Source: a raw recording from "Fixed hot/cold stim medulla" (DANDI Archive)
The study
The authors image calcium in the medulla (hindbrain) of live larval zebrafish while the water flowing past them is warmed and cooled, to study how medulla neurons represent hot and cold.

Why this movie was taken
It is one of many planes recorded one after another, each during its own run of the same roughly 18 min temperature sequence; it was not selected for its content and may be uneventful. Fish 94, 5 days post fertilisation, nac -/-; Elavl3-H2B:GCaMP6s; plane index 17, which can include neighbouring regions. The indicator is in neuronal nuclei: each small spot is a nucleus, brighter when its neuron is active. One grey two-photon panel, 0-1068 s, 171 frames, each a 6.3 s average, so faster events are blurred; 0.893 µm per pixel (field about 400 µm). Smoothed, fixed contrast, gamma 0.75, no motion or bleaching correction; speckle is photon noise and focus may drift. Approximate temperature (°C): 24.6 to 31 s; cools to 19.1 by 80 s; 24.8 by 109 s; hold; 30.0 by 168 s; 28.3 by 197 s; 32.8 by 226 s; near 31.8 to 311 s; 19.0 by 417 s; near 18.5 to 501 s; 24.4 by 544 s; hold; 31.4 by 629-667 s; hold to 730 s; 25.5 by 812 s; 24.2 by 873 s; 18.9 by 926 s; hold; 27.4 by 973-1007 s; hold; 25.2 by 1054 s; 27.9 at end.

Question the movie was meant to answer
Does nuclear fluorescence in this plane change with water temperature, and if so where and when?

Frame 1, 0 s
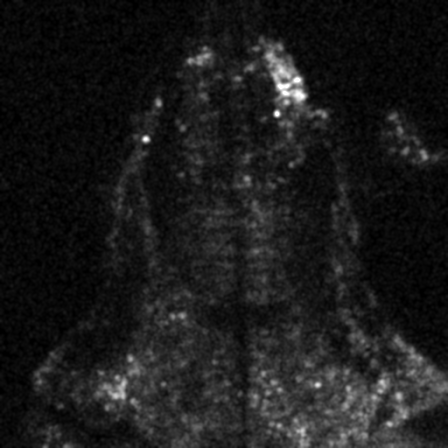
This is the hindbrain of a live 5-day-old zebrafish, whose neurons carry GCaMP6s in their nuclei. When a neuron fires, calcium enters and spreads into the nucleus, so the nuclear signal rises and then decays over seconds, giving a slow, smoothed record of firing. In larval zebrafish generally, sensory neurons of the trigeminal ganglion detect water temperature and pass it to the hindbrain, where neurons can follow absolute heat or cold, or warming or cooling, and help to adjust swimming. The coming ramps and holds separate these possibilities: a level-coding neuron should stay active through a hold, whereas a change-coding one should respond mainly during the ramp.

At the start, in water near 24.6 °C, activity looks uneven. Two halves flank a dark midline, and the tissue narrows toward what is probably the caudal medulla. There, one side holds a dense group of bright nuclei, while its counterpart is smaller and dimmer; a tilted plane or unequal expression could explain this as well as one-sided firing. The broad, probably rostral region holds many moderately bright nuclei, and a separate cluster beside the medulla may be a cranial ganglion. One frame cannot distinguish tonic firing from high baseline indicator, so no thermal response can be assigned yet.

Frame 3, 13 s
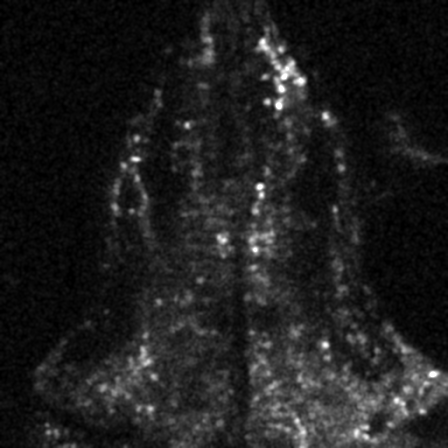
Scattered hindbrain neurons become more active while the water stays near 24.6 °C, so this is not a temperature response. Between 6 and 13 s the anatomy stays in register, yet individual nuclei brighten: a short chain beside the midline, small clusters facing each other across it, cells in the dense caudal group, and beads along the lateral edges. Much of the surrounding tissue changes little, which favours calcium entry into particular neurons over a general gain in signal. The near-symmetric medial clusters suggest a shared drive, perhaps a swim attempt or arousal as scanning light comes on, but behaviour is not shown.

The first step, from 0 to 6 s, is different: whole structures appear, shift or fade together, including the possible ganglion, so the imaged depth probably changed. The frame at 0 s is therefore a poor baseline for single cells, and the ganglion's dimming cannot be read as silencing.

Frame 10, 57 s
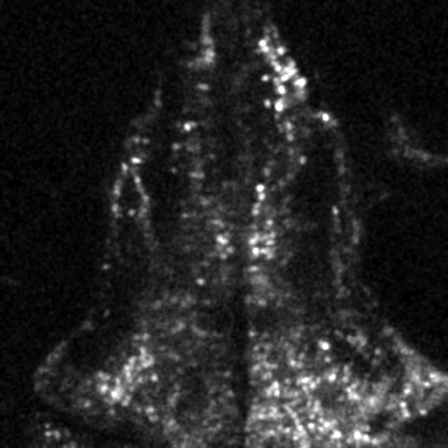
Hindbrain neurons become more active as the water cools, the first candidate thermal response here. Before cooling, medial nuclei that fired at 13-19 s wind down, and the cluster on the dense caudal group's side is about a quarter dimmer by 38 s, as expected when calcium clears after a burst. From 44 s, at about 23 °C, the decline reverses. By 57 s, near 21.7 °C, the medial clusters exceed their earlier peak by roughly a third, more on the dense side, and a nucleus of the midline chain lights again in place.

The broad, probably rostral field on the dense side rises by about 65% from 38 to 57 s. Across the midline, a lateral cluster has been brightening since before cooling began and gains less, so it is a weaker candidate. The dense caudal group in the medulla joins in modestly, about 14% brighter than at 38 s.

The tissue stays within about half a micrometre of its position and the nuclear pattern holds, so a focus shift is a poor explanation. Cold that simply brightened the indicator should lift all nuclei alike. Cold-driven input, perhaps relayed from trigeminal neurons, is plausible; arousal or swimming could also recruit these cells. The ramp is still running, so cooling rate and absolute cold cannot yet be separated.

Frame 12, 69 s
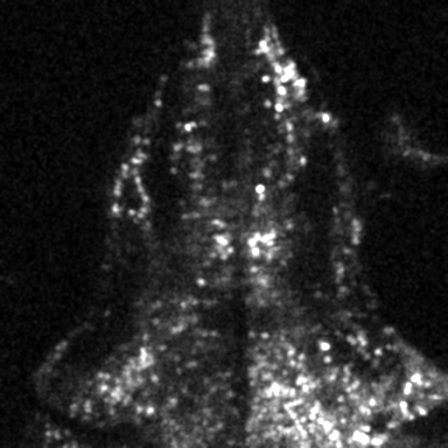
As the water cools from about 21.7 to 20.3 °C, neurons in the medulla join a response that is now widespread. The dense caudal group brightens in place, about 14% above 57 s and over 40% above its level when cooling began, and its counterpart across the midline gains about a third. Its brightest nuclei are probably clipped, so the true rise may be larger. This makes the dense group a candidate cold-responsive population.

The paired medial clusters keep climbing on both sides, by about a third since 57 s, with the larger share of the rise after 63 s. The midline nucleus just caudal to them stays bright. A shared input, such as cold drive or a swim-related command, could recruit both sides, but neither is shown.

The rostral field on the dense side gains a further quarter or so. The opposite rostral cluster stops growing: its bright centre loosens while nuclei around it brighten, so its total hardly changes. The tissue remains in register throughout, which favours calcium entry over drifting depth for the main rises, although a few rostral nuclei do exchange. The ramp is still running, so rate and level coding remain unseparated.

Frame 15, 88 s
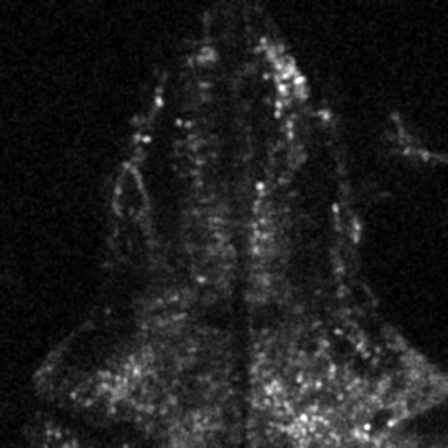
The hindbrain response peaks before the water is coldest. The rostral field on the dense side and the medial cluster on that side are highest at 69 s and already lower by 75 s, while the dense caudal group and its counterpart peak at 75 s. By 82 s, around the 19.1 °C minimum, all have dimmed by a seventh to a quarter. The tissue is still in register then, so this early fall is probably real. Because it begins while cooling continues, absolute cold alone is a poor explanation; adaptation, or weakening cooling drive, fits better.

By 88 s, with the water rewarming to about 20.7 °C, a further third or so is lost and most bright nuclei have gone. This second loss is less certain. Between 82 and 88 s the nuclear pattern changes abruptly, the lateral loop turns from beaded nuclei to a smooth outline, new nuclei appear along the same edge, and the possible ganglion sharpens. Different tissue has therefore begun to enter focus, so vanished nuclei need not be silent. The temperature change itself may be shifting the preparation. The dense caudal group's nuclei also rearrange, so no warming response can be assigned.

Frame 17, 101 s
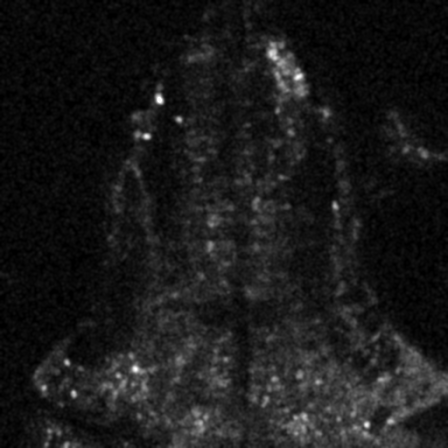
Most hindbrain neurons on the previously stronger rostral side lose signal as the water rewarms from about 20.7 to 23 °C, consistent with cold-related activity winding down, but the plane is still moving. Most of the loss occurs by 94 s, when crowded nuclei give way to a weaker, more diffuse texture. A few nuclei near the midline can be followed to 101 s and dim moderately. Slow GCaMP decay after reduced firing could explain that, as could partial loss of focus.

A few cells behave differently. Nuclei along one lateral edge stay bright or brighten, and a rostral nucleus on the opposite side brightens by 94 s and remains bright, arguing against a uniform loss of gain. They could be warming-responsive, but new nuclei also appear near that rostral margin, and by 101 s the midline chain on one side has faded while spots have emerged across from it. The dense caudal group also thins and dims. This mixed replacement favours continued tilt or depth change, so no warming response is secure.

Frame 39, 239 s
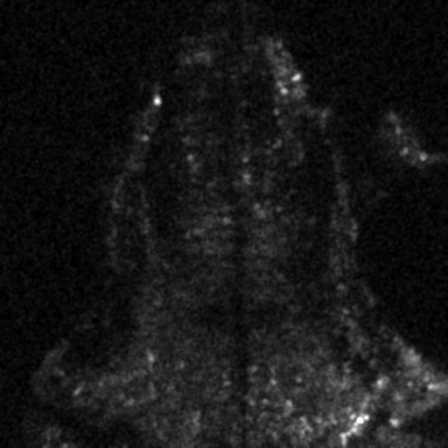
Neurons near the rostral edge on the dense caudal group's side, the same side that brightened most in the cold, become the best candidates so far for a heat response. They stay modest through the hold near 24.8 °C, then a group brightens from 157 to 170 s, at about 30 °C. It dims by 195 s after slight cooling, brightens again by 214 s during reheating, and is weaker by 239 s, at the hot plateau. That order suits warming-sensitive input or adaptation better than simple level coding. A nucleus on the lateral margin of that side follows much the same course. Just lateral to the group, a string of nuclei appears by 176 s, dips during reheating and is bright again at 239 s, so it might follow sustained heat. A single elongated cell flares only at 176-182 s.

The opposite rostral cluster brightens at 126-132 s without a temperature change, then fades with heating. Heat may suppress that side, but tissue tilt could produce the same left-right exchange. The lateral loop changes outline at 170 s and partly returns by 195 s, and the possible ganglion later fills with new nuclei. The nuclear pattern also changes most abruptly near 176 s and 207-214 s, just when these groups switch, so focus probably shifts with temperature. The dense caudal group dims overall, giving no clear heat response.

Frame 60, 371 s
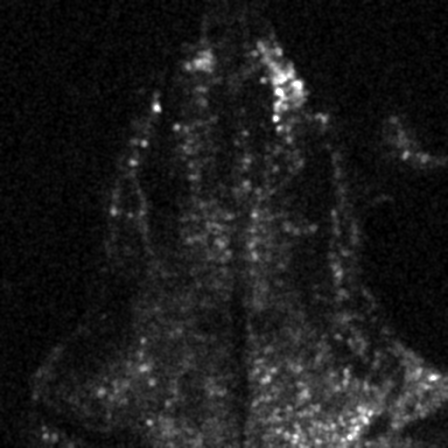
The dense caudal group in the medulla responds again to cooling, brightening as the water leaves the hot plateau. It changes little through the hold to 308 s, starts to rise by 339 s, near 28 °C, is clearly brighter by 352 s, near 27 °C, and reaches nearly three times its plateau level by 371 s, near 24.6 °C; its dimmer counterpart follows. Several nuclei there can be followed as they brighten in place, which favours real calcium entry. Because the water is only back to its starting temperature, absolute cold is a poor explanation. Cooling-rate drive, or release from suppression by heat, fits better.

The medial clusters behave differently. They stay nearly flat until 364 s, through almost 50 s of equally fast cooling, and only then begin to brighten on both sides. Cooling rate alone therefore does not drive them; they may need the water to fall to about 25 °C or below.

The whole tissue also moves rostrally by about 2 µm between 333 and 364 s, and nuclei appear and sharpen across it, so returning focus probably inflates the rise.

The rostral string I linked to sustained heat stays bright through 352 s and then merges into a field of newly bright nuclei, weakening that reading.

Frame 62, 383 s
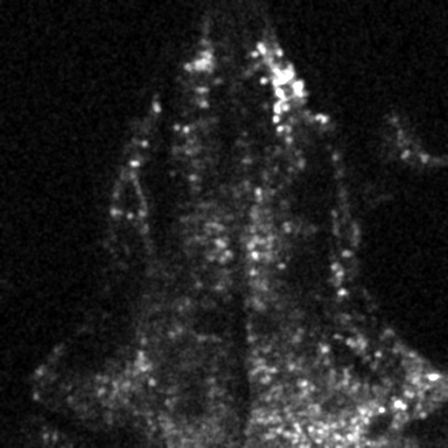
The caudal medulla's neurons keep gaining calcium signal as the water cools through about 23 °C, extending the response that began on this ramp. In the dense caudal group the core nuclei brighten again by 383 s and stay in place, and the smaller counterpart across the midline rises by about half. Continued cooling-rate drive, release from heat suppression, or slow nuclear calcium accumulation could all explain this. Because the water is now below its starting temperature, cold itself may begin to contribute.

The paired medial clusters brighten faster still. The one on the dense side nearly doubles in 12 s and its partner gains about 40%, repeating their behaviour in the first cooling and making a cooling-related input more plausible. The nucleus beside the midline, just caudal to them, lights again at the spot where one was bright in the first cooling. Nuclei in the lateral strand on the dense side rise in place over both steps, while one on the opposite edge dims, so overall gain is not the cause.

Both rostral fields also gain about 40%. Some nuclei near the midline fade there while others sharpen into view nearby, so depth drift probably adds to the rostral rise, and it is a weaker sign of firing than the in-place caudal and medial changes.

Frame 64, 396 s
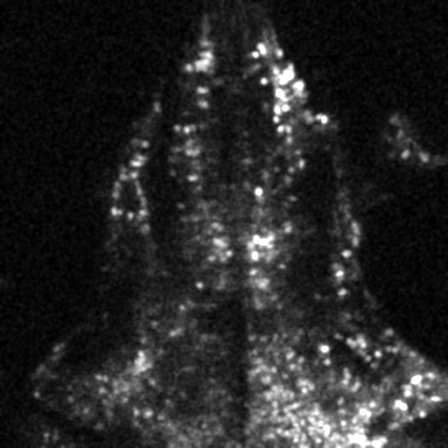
As the water cools from about 23 to 21.5 °C, the strongest gain moves to the medial cluster and rostral field on the side of the dense caudal group. The medial nuclei there brighten in place by 390 s and again by 396 s, while their partners across the midline rise less. The nucleus beside the midline, just caudal to them, has climbed stepwise since 371 s and is near its brightest by 390 s, as expected for a run of firing summed by slow nuclear calcium. A nucleus at the same spot was bright near the same temperature in the first cooling, and also at 13 s in steady water, so cooling may recruit it without being its only drive. This strengthens the link between the medial clusters and cooling, but cooling rate and absolute cold still change together.

The dense caudal group largely holds its level, perhaps because its drive has plateaued, although its brightest nuclei may be clipped.

Several rostral nuclei also brighten in place, and both rostral fields rise by about a third, the dense side's from a much higher level. Some nuclei replace one another at the rostral margin, and the lateral loop gains beaded nuclei, so depth drift probably adds to this broad rise.

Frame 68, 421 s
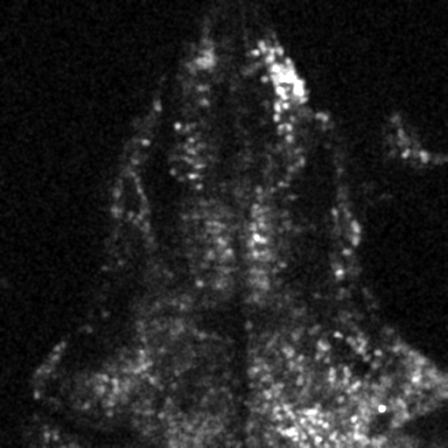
The dense caudal group in the medulla stays strongly active to the end of cooling, and its lateral edge fills with more signal by 408 s, near 20 °C, and remains bright at 421 s, near 19 °C. That small late rise makes my suggestion that its drive had plateaued less certain. Many core nuclei now merge, though, so clipping and focus limit how much is new firing.

Other cells wind down before the ramp ends. The medial cluster on the dense side peaks at 396 s, near 21.5 °C, and loses about a third by 421 s, keeping a bright core, while its partner falls less. The midline nucleus fades steadily from 402 to 421 s, as expected when calcium clears after a burst. The rostral field on the dense side loses about a fifth. The same early peak came in the first cooling. Adaptation could explain it, since the water is still cooling until about 417 s and is getting colder throughout, so neither steady cooling rate nor cold level predicts a decline.

However, the lateral loop again loses its beaded nuclei, as it did near the first cold minimum, and one rostral nucleus appears from 408 s onward. Depth drift therefore probably contributes, and the cold hold will be a cleaner test of rate against level coding.

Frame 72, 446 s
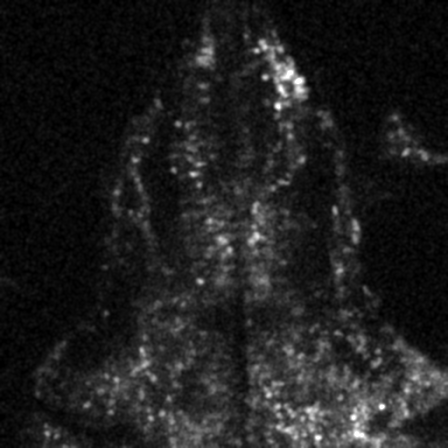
The dense caudal group in the medulla begins to wind down during the cold hold. Its core nuclei dim gradually in place from 421 to 446 s, and the merged patch separates into individual cells. The nuclei trailing rostrally from it fade more. Because the water stays near 18.5-19 °C, this first test argues against absolute cold alone setting their activity; fading cooling-rate drive or adaptation fits better. The core is still bright about 29 s after cooling ended, longer than slow nuclear GCaMP decay would probably explain, so some firing may persist, or baseline indicator is high here.

The medial clusters diverge: the one on the dense side weakens modestly, while several nuclei across the midline hold or brighten slightly, so this is not a uniform loss of gain. The rostral field on the dense side fades broadly, but nuclei also emerge rostrally across the midline and one brightens near the rostral margin. Tilt or depth drift therefore probably contributes, and may exaggerate the caudal decline.

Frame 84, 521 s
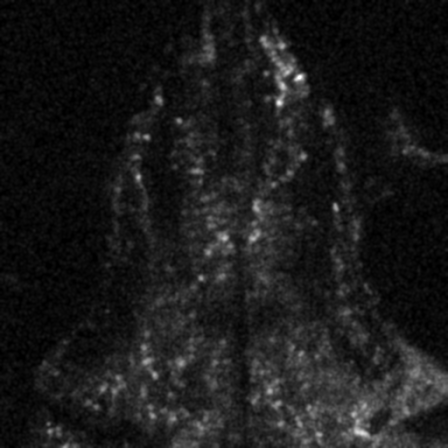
Medulla neurons settle into a fairly steady state during the cold hold, then lose signal once rewarming begins. The dense caudal group dims by about a quarter from 446 to 477 s and then stays level to 503 s, some 85 s after cooling ended, while the paired medial clusters hold throughout. Slow GCaMP decay cannot explain so long a plateau, so it is either sustained firing in the cold or high baseline indicator. Baseline is the likelier reading: the plateau is no brighter than the same groups were in the opening 24.6 °C water, when much the same nuclei were in view. This supports my 446 s argument that cooling drive and adaptation, more than cold level, set the larger changes.

The next fall comes between 509 and 521 s, as the water warms to about 21 °C. The caudal core, both medial clusters and the rostral field on the dense side dim together by a sixth to a quarter, as release from cold drive would predict. However, the tissue also shifts caudally by about 1-2 µm, nuclei in the lateral loop are replaced, and the possible ganglion loses its distinct nuclei. As in the first rewarming, movement probably causes much of this loss.

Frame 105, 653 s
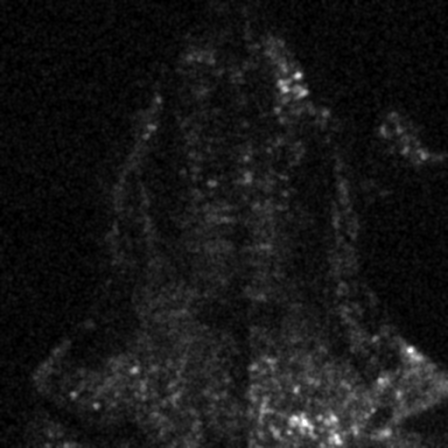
Neurons near the rostral edge, on the dense caudal group's side, again become the leading heat candidate. They change little through the hold near 24.4 °C and at 635 s, just after heating starts, then brighten from 641 to 653 s, as the water warms from about 27 to 29 °C. A marginal nucleus on that side rises with them, as it did in the first heating. A few nuclei were already visible in the group, so calcium entry is plausible. The rise falls within the ramp, so warming drive or a warmth threshold fits it, and sustained heat is not needed.

Focus is a serious rival. The nuclear pattern changes abruptly at 641 s, at the same moment and with the same caudal movement of 1-2 µm, the possible ganglion fills with nuclei and a transverse row of medial nuclei vanishes. The opposite rostral cluster is weaker than in the hold, but it had already faded by 635 s, when the water had barely warmed, so heat need not be the cause.

That row and a midline column had replaced the paired medial clusters by 540 s, confirming that depth change contributed to their loss. The dense caudal group keeps a modest signal through the 24.4 °C hold and loses only a little more with heating, which could be heat suppression or focus.

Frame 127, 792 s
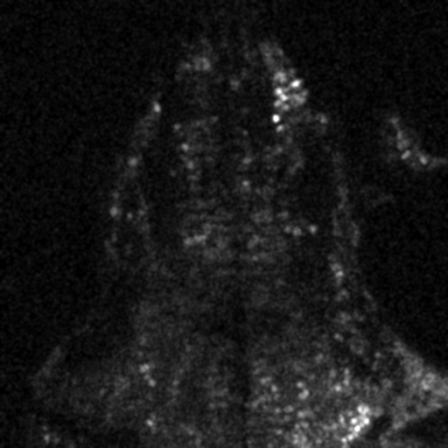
Neurons of the dense caudal group in the medulla gain activity again as the water cools from its second hot plateau. They stay modest through the hold near 31.4 °C and the first half-minute of cooling, rise by 766 s, near 29 °C, and by 792 s, near 27 °C, are over half again as bright. Because the water is still warmer than at the start, absolute cold cannot explain this. The repeat of the earlier hot-to-cool rise, with a similar lag, strengthens cooling-rate drive or release from heat suppression. A short row on the dense side also emerges during cooling, but the medial clusters gain only about a fifth, as in the warm part of the second cooling.

Rostrally, the group that brightened at 653 s stays up to 660 s and fades by 678 s, just after the water stops warming, which suits warming drive or adaptation better than sustained heat. A more lateral string replaces it and stays bright into cooling, as in the first cycle. An elongated cell flares at 660-672 s at the place where one flared at 176-182 s, so it too may be heat-linked.

Depth probably contributes: the tissue shifts rostrally by 2-3 µm during cooling, just as it did in the second cooling, and one lateral-edge nucleus and one beside the caudal group appear before cooling begins.

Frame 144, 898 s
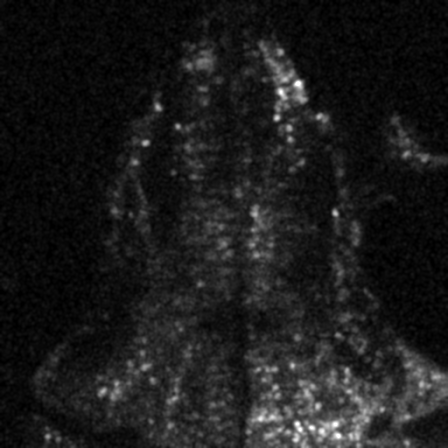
Medulla neurons respond to renewed cooling. As the water drifts only slowly from about 25.5 to 24.5 °C, the dense caudal group loses nearly a third of its signal from 810 to 861 s, which weakening cooling drive would predict, although the tissue also moves back caudally by about 2 µm. After faster cooling begins at 873 s, some nuclei are brighter by 880 s. By 898 s, near 21.7 °C, the dense group has regained its 810 s level, brightening widely toward the midline, and its counterpart gains bright nuclei. The paired medial clusters rise too, by about half on the dense side and a quarter across from it, repeating the earlier coolings. Because the heat ended long before, release from heat suppression now looks less likely as the main cause. Cooling rate and absolute cold still change together.

Depth drift probably contributes: medial-edge nuclei in the caudal group already emerge by 861 s, while the short row on the dense side and the transverse row opposite fade. The lateral rostral string stays bright well below hot temperatures, so sustained heat is a poor explanation for it; high baseline indicator is likelier.

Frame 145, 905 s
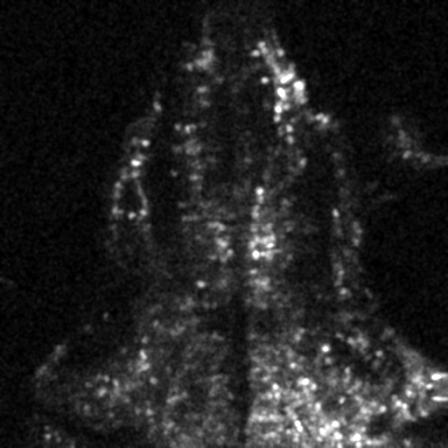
The medial hindbrain neurons that fired in the earlier coolings appear active again as the water cools from about 21.7 to 21.0 °C. The cluster on the dense caudal group's side more than doubles in one 6 s step, with several faintly visible nuclei brightening in place, while their partners across the midline rise by about half. The nucleus beside the midline, just caudal to the cluster, goes from barely visible to fully bright at the same spot as in both earlier coolings, near 21-22 °C each time. This repeat strengthens a cooling-related input, but rate and cold level still change together.

The speed is not a safe measure of the response, because the imaged depth jumps at the same moment. The nuclear pattern changes more in this step than at any other point of this cooling, the lateral loop more than doubles and regains its beads, and the rostral field, the dense caudal group and its counterpart all rise by a third to a half or more at once. On the dense side, rostral nuclei replace one another, and a bright nucleus and marginal streaks appear. Temperature-linked depth drift probably recurs with each cooling, so the step mixes new firing with cells coming into focus; the gradual in-place rises of the earlier coolings are better evidence.

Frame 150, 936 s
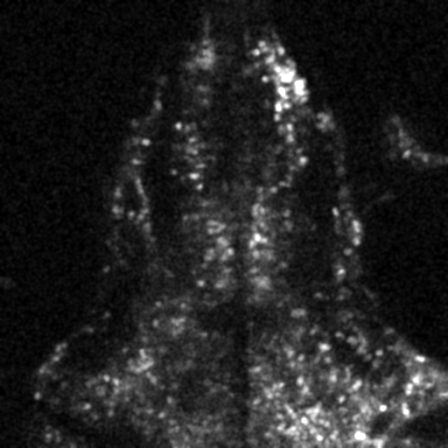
Medulla neurons of the dense caudal group stay strongly active to the end of cooling and about 10 s into the cold hold, their core brightening and partly merging by 936 s. Slow nuclear calcium decay could bridge so short a hold, so this does not yet show that cold level sustains them.

The medial clusters diverge as they did at the second cold minimum. On the dense side, nuclei stay bright to 917 s, then weaken as the ramp ends, while their partners across the midline hold or brighten slightly. Fading cooling-rate drive or adaptation could explain the decline, and the repeat makes uniform gain loss unlikely. The nucleus beside the midline fades gradually from 917 s, consistent with calcium clearing after a burst.

The rostral field on the dense side also dims, mainly after 917 s, but its marginal streaks vanish, the lateral loop loses its beaded nuclei and a new short chain appears caudal to the dense group. Renewed depth drift therefore probably contributes, possibly to the medial change too.

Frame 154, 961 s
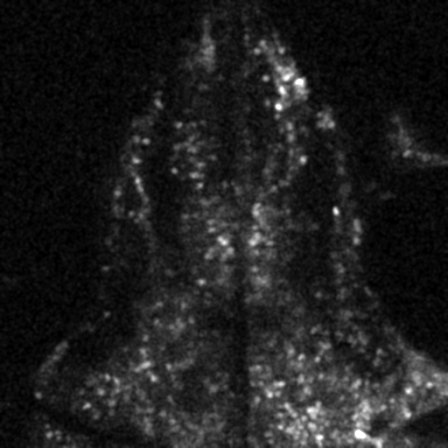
Medulla neurons of the dense caudal group wind down during the cold hold, before any rewarming. Their merged core remains bright at 942 s, dims clearly by 949 s, then falls more slowly to 961 s, about a third in all, separating into individual nuclei that stay in place. The counterpart and the nuclei trailing rostrally also weaken. The lateral loop and possible ganglion keep much the same form and the tissue stays in register, so this decline is good evidence for falling nuclear calcium. Because the water stays near 18.5 °C throughout, absolute cold cannot account for it; fading cooling-rate drive or adaptation fits, as in the previous cold hold.

A single nucleus on the dense side's lateral edge does the opposite, climbing in place from 930 to 955 s. Since temperature is constant, this is not a response to warming; sustained cold, spontaneous firing or a small local focus change could explain it. The medial clusters diverge again: the dense side's dims by about a sixth, while its partner hardly changes.

Rostrally, the dense side's field falls only slightly, though marginal nuclei blur or disappear, so local focus change may still contribute there.

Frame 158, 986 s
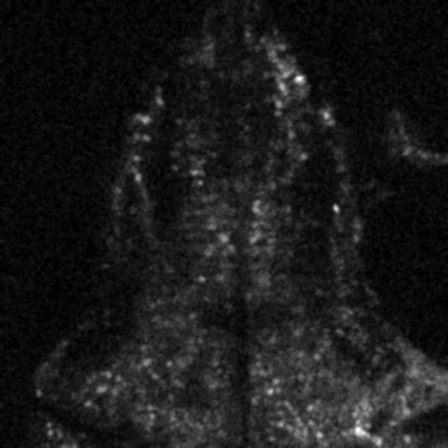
Neurons through the medulla and the rest of the hindbrain lose signal as rewarming begins, and no group shows a convincing response to warming. The dense caudal core and paired medial clusters decline only slowly to 974 s, in the last of the cold hold. They then fall by about a quarter to a third by 986 s, as the water warms from about 18.7 to 22 °C. The fall starts with the ramp, as release from cold drive or suppression by warmth would predict, with slow nuclear calcium decay smoothing it.

However, the tissue also begins to move caudally, by about 1 µm at 986 s, the lateral loop loses its beads, and the rostral field on the dense side blurs from crowded nuclei into diffuse texture. Thermal movement therefore probably contributes, as in both earlier rewarmings, making this loss weaker evidence than the caudal decline to 961 s.

Gain has not fallen everywhere: a few nuclei in both lateral strands sharpen or hold, though focus could do this. The dense side's lateral-edge nucleus persists but does not brighten with the ramp, so it shows no sign of warming sensitivity.

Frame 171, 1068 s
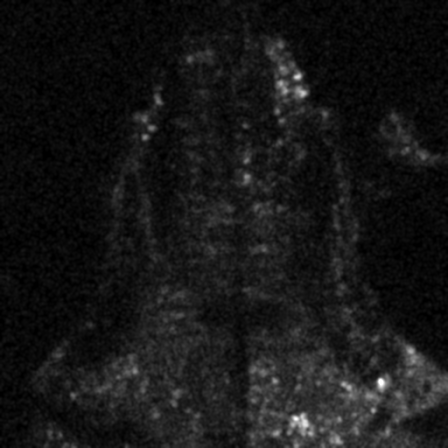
Neurons in the dense caudal group of the medulla keep a modest signal as the water cools to 25.2 °C by 1054 s, gaining only a few percent. This cooling is about as fast as the earlier ramps but is brief and stays warm. Cooling rate alone therefore does not bring back the strong response; the group may also need longer cooling or lower temperature, although changing depth could hide a response.

The paired medial clusters fade mostly by 1011 s, before appreciable cooling, while a midline column of nuclei emerges and the possible ganglion fills with nuclei. The same replacements occurred around earlier warm periods, so depth change is likelier than silencing.

Rostrally, the dense side's group near the rostral edge appears by 1011 s, persists through cooling and brightens by 1068 s during final reheating. The opposite cluster, bright at 1043 s, fades by then, repeating the earlier heat-linked exchange. Heat-driven activation and suppression remain possible, but tilt could produce both. A nucleus lateral to the dense side's group emerges at 1062 s and is strongly bright at 1068 s. One at the same spot brightened during the two main heatings too, so it is a candidate warming-responsive cell, but each time the plane was also shifting.

